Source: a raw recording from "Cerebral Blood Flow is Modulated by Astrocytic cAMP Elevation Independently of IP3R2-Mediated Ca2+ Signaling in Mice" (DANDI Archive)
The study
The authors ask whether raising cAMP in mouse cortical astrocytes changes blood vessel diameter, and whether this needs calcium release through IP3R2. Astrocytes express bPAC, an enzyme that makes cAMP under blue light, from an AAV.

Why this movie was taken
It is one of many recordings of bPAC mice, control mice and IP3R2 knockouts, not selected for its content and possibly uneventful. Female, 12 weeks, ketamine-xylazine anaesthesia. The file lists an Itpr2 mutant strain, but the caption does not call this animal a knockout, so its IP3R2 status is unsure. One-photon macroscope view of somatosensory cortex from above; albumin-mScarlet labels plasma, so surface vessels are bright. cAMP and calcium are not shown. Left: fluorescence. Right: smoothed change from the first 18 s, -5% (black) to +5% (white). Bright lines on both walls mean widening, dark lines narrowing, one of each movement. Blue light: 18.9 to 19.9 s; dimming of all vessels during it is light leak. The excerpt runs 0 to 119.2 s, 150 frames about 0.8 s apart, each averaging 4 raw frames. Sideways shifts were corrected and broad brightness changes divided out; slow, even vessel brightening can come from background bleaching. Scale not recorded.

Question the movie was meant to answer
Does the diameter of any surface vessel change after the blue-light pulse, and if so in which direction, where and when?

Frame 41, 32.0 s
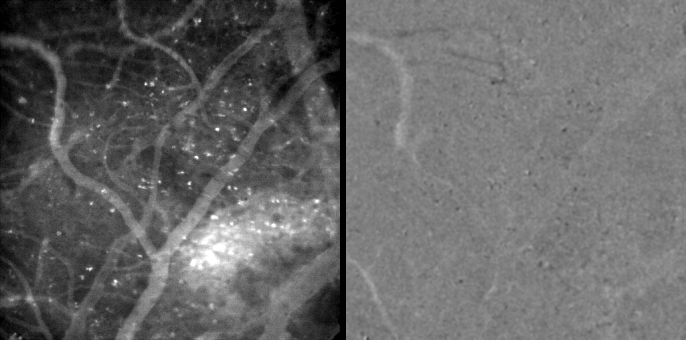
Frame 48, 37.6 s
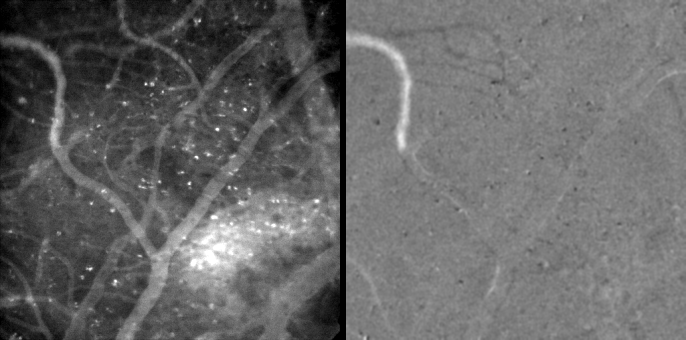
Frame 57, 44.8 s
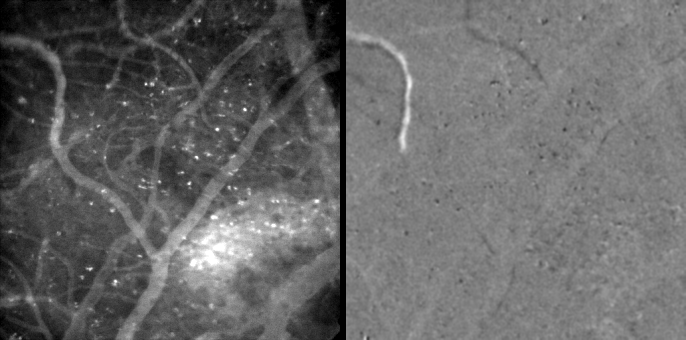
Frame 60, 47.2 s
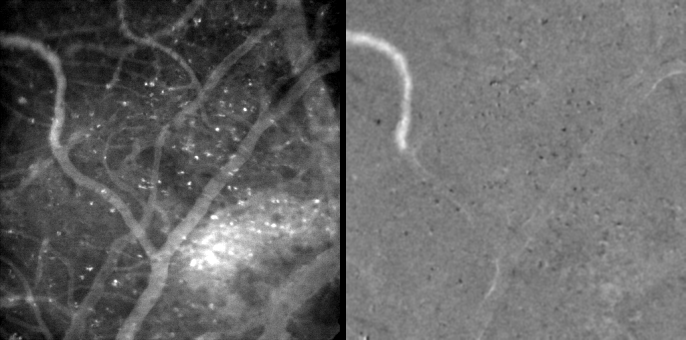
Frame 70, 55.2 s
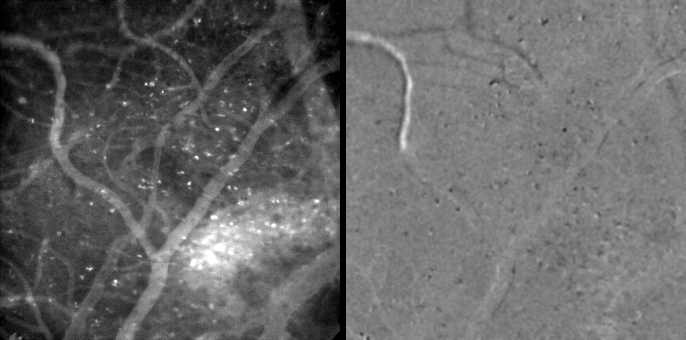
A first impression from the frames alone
One venous-looking segment gains and slowly loses plasma signal after the pulse, with a sharp end at the junction. Seen: albumin signal fills the lumen from about 28 s, is strong by 36.8 s, stays raised with fluctuations until about 91 s and is near baseline at 119.2 s. It stops at the side branch, and no matching bright band continues into the left arm. The same segment, with the same lower end, was weakly bright at 3.2 to 6.4 s and dark at 13.6 to 15.2 s, so it was labile before light, but the later change is much larger and longer. Known: red cells exclude the dye and absorb light, and at a diverging bifurcation the low-flow daughter often receives plasma-rich blood. Inference: if the trunk drained into the Y, its plasma should continue downstream as a stream. The sharp end therefore suggests very low trunk flow, or blood entering the trunk from the junction and being skimmed of red cells. A light-triggered redistribution of flow could produce this without a calibre change. One trial cannot link it to cAMP.

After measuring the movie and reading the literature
Bright brain-surface vessel stretch starts at a junction
In one recording after a light pulse, a surface vessel segment of a mouse's brain carried more plasma dye for about a minute with little or no widening, and small time lags, clearer in a second mouse, suggest that blood enters at the sharp end of the bright stretch rather than stopping there.

The link to light or cAMP cannot be tested here: one trial, no sham, and one control with a shorter pulse. What follows concerns the vessel only.

The first reader saw one segment fill with plasma signal and end sharply at a junction. That is in the pixels. The trunk lumen rises from -0.02 ± 0.27% to +1.5% at 36-60 s and is at +0.4% by the end, while the middle of the arm stays within 0.1%; the arm's top does brighten by up to 0.5% relative to tissue. The rise passes the pre-pulse range near 32 s. Full width at half maximum hardly changes, although a small widening near the junction is not excluded. The trunk was labile before light, with peaks 5-6 times smaller.

The interpretation needs a change. In three dips the trunk carries two parallel streams, bright on the side-branch wall and dark opposite, whose border shifts about 2 px while the walls move at most 0.34 px. Shifts of this border appear first beside the junction and reach the field edge 0.77 s later. All 24 comparisons have this order, but only 8 exclude zero, mainly for stream position, and the lags are below one frame. A cruder earlier test and the onset times did not show it. Alone, this is suggestive that the sharp end is upstream.

Rec_16130188, another bPAC mouse, makes it firmer. A large vessel brightens on one side of a fixed boundary, and after the pulse the signal is delayed steadily from 0 to 0.94 s over nine sites (r about 0.9). It differs in still rising at the end, and farther beyond the boundary its vessel also brightens somewhat. So 2 of 6 movies show the pattern: 2 of 5 bPAC, 0 of 1 control. Stasis is unlikely in these two segments.

The simplest account, inferred, is a confluence, probably venous (about 55%): a larger share or lower haematocrit of a plasma-richer input brightens mainly the vessel downstream. A resting step at both boundaries fits. The feeder is not identified, and fast side-branch signals oppose the trunk's, which leaves a skimming, diverging junction possible (about 25%). Oxygenation may contribute to brightness.

Averaging four raw frames limits timing to interpolated lags but cannot order them in space; no temporal smoothing was found.

The source paper could not be found; the record asks about diameter. The nearest paper opened, PMC7571285, shows flow-driven haematocrit redistribution and converging streams in artificial networks. What is left as new is an in vivo example, with flow direction readable from ordinary plasma movies.

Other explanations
- Plasma skimming at a diverging junction (arm feeding trunk and side branch; the reader's second reading), about 25%. For: flow leaves the junction into the trunk; fast side-branch and trunk signals are opposite. Against: the trunk is as wide as the arm and seems fast, and the side-branch mouth brightens rather than darkens. Deciding test, line scans or labelled red cells in all three limbs, cannot be run.
- Trunk draining into the Y with negligible flow, or stasis, about 5%. Against: reversed lag order and sub-second transport over about 120 px.
- Opposed streams leaving by the side branch, about 5%. For: nearly full-width boundary. Against: lag order.
- Oxygenation or absorption change in the incoming blood without haematocrit change, about 7%. Not testable; it would have the same flow direction.
- Focus, motion, bleaching or processing artefact, about 3%. Against: mid-arm flat, walls nearly still, two-stream switching, transport lags, second mouse.
Separate question: spontaneous vasomotion as the trigger is not excluded; pre-light swings exist, with peaks 5-6 times smaller.
Could processing make it? Averaging 4 raw frames sets 0.8 s sampling and makes lags interpolated, but cannot order them in space. There is no temporal smoothing (lag-1 noise -0.008). Row-by-row camera readout is unlikely: raw frames are 0.2 s, the lags are longer, and in rec_16130188 the path turns up and down while lags keep growing (inference). The change panel divides by an 18 s baseline in which the trunk was already unstable, which affects size; the raw panel shows the same rise (peak 115 to 128 units). The excerpt ends before full return can be judged.

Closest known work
Nearest opened: PMC7571285 (passages), artificial microvascular networks. Same: changing flow in one channel redistributes haematocrit elsewhere, and converging streams give skewed lateral distributions. Differs: in vitro, capillary scale, mostly diverging bifurcations. Left as new: an in vivo pial example in which a segment's plasma signal changes and two streams switch, with a direction readable from lags.
- PMC4735796 (opened, passages): simulation of two streams merging at a confluence with a cell-poor region; no in vivo switching.
- PMC10487464 (opened, passages): same label and macroscope approach; diameter only.
- PMC9606131 (opened, passages): introduces the label; widths and red-cell velocity from signal lags in capillaries, so lag-based flow reading is not new.
- PMC12698288 (opened): no match for bPAC, cAMP, hematocrit or laminar.
- PMC4468581 (abstract only): astrocyte ChR2 raises blood flow.
- PMC6941945, PMC6277127 (abstracts only): red-cell phase separation; depth-dependent haematocrit.
No paper found in searches 12, 24, 26, 27, 31 and 35 shows this. That streams stay unmixed after venules join is established knowledge, not checked here in an in vivo paper.

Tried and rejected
- Whole-trunk movement or focus as the cause of the dips: walls move at most 0.34 px against 2 px for the lumen peak.
- A plasma stream continuing along the arm or stem: thin bright and dark wall lines there are opposite-signed and persist to the end, as slow movement would give.
- The small top network as the trunk's complement: r = 0.14 before light, -0.20 after.
- First frame-difference lag test between trunk ends: noisy (r = 0.30 at +1 frame, -0.36 at +2), with the positive peak pointing opposite to the later result. Replaced by high-pass correlations over five segments with a bootstrap; the change of method was made after seeing it.
- Half-rise times along the trunk (35.2 or 36.0 s) show no order.
- Automatic survey of bright components: mixes wall lines and speckle. The control reaches 455 px late, and rec_16130152 865 px, so it cannot by itself separate bPAC from control.
- rec_16130188 segment B: lags 0, 0.63, 0.89, 1.6, 1.6 s, too coarse to count.

